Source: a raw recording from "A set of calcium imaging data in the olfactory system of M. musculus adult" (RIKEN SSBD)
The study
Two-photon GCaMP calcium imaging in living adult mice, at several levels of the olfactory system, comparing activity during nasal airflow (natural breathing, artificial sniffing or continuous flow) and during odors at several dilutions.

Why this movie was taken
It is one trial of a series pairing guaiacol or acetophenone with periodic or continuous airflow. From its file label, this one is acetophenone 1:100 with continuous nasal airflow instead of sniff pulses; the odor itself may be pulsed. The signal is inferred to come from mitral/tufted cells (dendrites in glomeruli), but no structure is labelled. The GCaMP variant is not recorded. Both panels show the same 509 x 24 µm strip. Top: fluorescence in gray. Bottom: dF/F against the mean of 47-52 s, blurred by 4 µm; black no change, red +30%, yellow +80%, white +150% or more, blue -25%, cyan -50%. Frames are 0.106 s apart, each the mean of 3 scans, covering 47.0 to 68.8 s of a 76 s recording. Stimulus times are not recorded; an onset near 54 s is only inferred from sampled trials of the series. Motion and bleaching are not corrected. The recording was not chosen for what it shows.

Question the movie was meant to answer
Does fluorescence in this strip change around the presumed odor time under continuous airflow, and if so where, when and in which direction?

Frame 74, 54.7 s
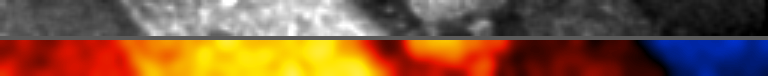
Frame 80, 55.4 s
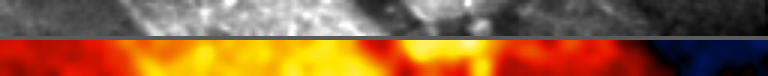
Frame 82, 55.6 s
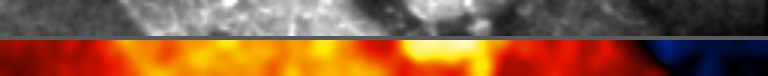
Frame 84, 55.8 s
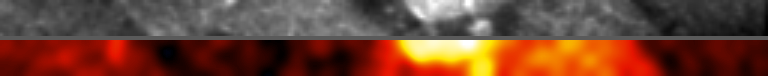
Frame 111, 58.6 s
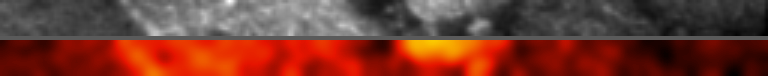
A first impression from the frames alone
The far end reverses sign during the train, from suppression to pulsing excess, and the excess outlasts the bursts. Seen: the far end falls while the other tissue brightens (54.7 and 55.0 s), stays mostly below baseline to 55.6 s, turns positive by 55.8–56.9 s, reaches roughly 20% near 58.1 s, and remains raised at 61.3–62.6 s when the strongest responders are below baseline. The border stays sharp throughout. Inference: fast lateral inhibition may depress within one or two cycles and reveal slow excitation, or a weakly tuned receptor may be recruited as odor accumulates. Release from inhibition alone does not explain a rise that starts while its neighbours still burst.

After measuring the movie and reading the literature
Acetophenone first dims, then slowly brightens one patch
In three of three acetophenone recordings from one spot in a mouse's olfactory bulb, a patch of tissue dimmed at once and then slowly brightened past its starting level, staying bright for about five seconds after its strongest neighbour's last burst; in none of three weaker guaiacol recordings did it brighten during the bursts.

What cannot be tested comes first. There is no calcium-insensitive channel, no view of sensory terminals or inhibitory cells, no acetophenone dilution series and no stimulus trace. The cause is therefore inference.

What is seen is solid for one patch in one field. In 3 of 3 acetophenone trials the far end dims in the first cycle (-9, -7, -13% cycle means), turns positive in the third, and reaches +16, +16 and +23%, against baseline cycle means within about 3%. It falls to noise 4.6-5.2 s after region A's last peak. In 0 of 3 guaiacol 1:1000 trials does it rise during the train. There the first cycle dims in 3 of 3, but in 152 later cycles scarcely leave the baseline range. The six movies show the same field (image correlation 0.95-0.997; mirrored control negative), so animals are not replicated, and odor and dilution change together.

Averaging, blur or the reference window could not create a reversal in one trace, though display rendering makes percentages approximate. Lateral shift is at most a quarter of a display pixel. Structure persists but matches less well during the dip (0.83-0.87), so a small focus change remains possible. Light bleed fails for the slow course: C's first burst was about +110% while the patch fell. It may feed the pulses, which copy B and C at zero lag in both continuous trials (r 0.86-0.94), though not cleanly in the periodic one.

The likeliest account (about 55%) is fast suppression as the first glomeruli fire plus a slower excitation that exceeds it. Rebound alone fits poorly, because the excess begins while A and B still burst. The reader's 'lateral inhibition' is unproven: the dip begins within one frame of A's burst, and C dips before firing in 4 of 4 continuous trials. Loss and later facilitation of sensory input would look the same (about 25%).

Three results narrow the finding. The left end also outlasts the train in 3 of 3 guaiacol trials, C is raised after the train in 147, and 149 has a small late rise. A persistent excess is therefore not special to this patch, and I drop the idea of an inverted after-map.

The source paper could not be opened (a check holds no text). The nearest paper opened, PMC8059884, already reports biphasic drive and slow recruitment of weak glomeruli; PMC8578712 shows suppression masking a slow increase. Left as new is this order, followed in one patch across six trials: a new case of a known kind.

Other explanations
1. The slow course is already in the sensory input (early loss of ongoing drive, then facilitation or lingering odor): about 25%. For: PMC8059884 found M/T suppression nearly always matched by reduced glutamate, and slowly increasing responses in weak glomeruli at high dose. Against: suppression was abolished by APV+NBQX in PMC8578712. Not separable here.

2. Release from inhibition or rebound alone: about 10%. For: C and B adapt strongly; 149 rises late to +3 to +7%, outside its baseline range, after the train. Against: the excess starts in the third cycle while A and B still burst, in 3 of 3; the late rise is only in 1 of 3 guaiacol trials and small.

3. Out-of-focus light from C and B: about 3% for the whole course, more for the pulses. For: zero-lag correlation in the two continuous trials. Against: if the pulse ratio (0.077 to 0.16) were bleed, C's first burst of +110% would give about +50%, but the patch fell 12-14%; in 147 the best match is one frame later (r 0.88, against 0.76 at zero lag); C is below baseline at 1.2-2.6 s after A's last peak in 145 and 146.

4. Axial focus, motion or blood volume: about 7%. Lateral shift at most 0.25 display px; fine structure in columns 650-760 still correlates 0.83-0.93 during the dip and 0.95-0.97 after the train, but that window includes C's moving border contrast. The dip is too fast for hemodynamics (established knowledge); a slow hemodynamic part of the tail is not excluded.

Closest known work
PMC8059884 (opened, passages): nearest. Glutamate input and calcium in mouse M/T glomeruli over repeated inhalations: facilitating, suppressive and biphasic (3.5% of glomerulus-odor pairs) responses; higher odor recruits slowly increasing responses in weakly responsive glomeruli. Left as new: this order (fast dip, then excess from the third cycle, outlasting the bursts) followed in one patch over six trials; I did not find it in the passages read.

PMC8578712 (opened, passages): APV+NBQX replaces suppressive M/T responses with a slow tonic increase. Same: two opposed components. Differs: revealed by drugs, not by time.

PMC12236928 (opened, passages): early glomeruli suppress M/T cells of later ones. Differs: within one sniff; no later reversal in the passages read.

PMC11908152 (opened, passages): suppression to excitation with concentration. Differs: across dose, not time.

PMC3610170 (opened, passages): adapting M/T responses, and offset responses from sniff bursts; no matching course found.

PMC7335155 (opened, passages): inhibitory responses in sensory neurons; relevant to rival 1.

PMC4863144, PMC4219419, PMC6597857: abstracts only.

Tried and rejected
First colour decoding used pure primaries and fitted poorly; redone. First registration run failed on a library argument; rerun. Rejected as the whole cause: light bleed, lateral motion, clipping, repeated frames.

Results against the reading: no resolvable delay between A's burst and the dip; in the continuous trials the far pulses copy B and C at zero lag (r 0.86-0.94); 152's suppression beyond the first cycle is hardly outside baseline; 149 shows a small late rise after offset; an outlasting excess is not unique to this patch, since the left end stays +15 to +20, +10 to +15 and +7 to +8% after guaiacol trains; in 147 C is also +10% at 1.2-2.6 s after A's last peak; fine-structure match drops to 0.83-0.87 during the acetophenone dip, so focus change is not cleanly excluded.

Processing: averaging 3 scans and the 4 µm blur can mix light across the border (about 6 raw pixels) but cannot give opposite signs 30 or more display pixels away; the 47-52 s reference cannot create a reversal within one trace; the excerpt ends at 68.8 s, after the return. The rendered colour panel and unknown offset make percentages approximate. The offset-response search was refused, so that literature is under-sampled.

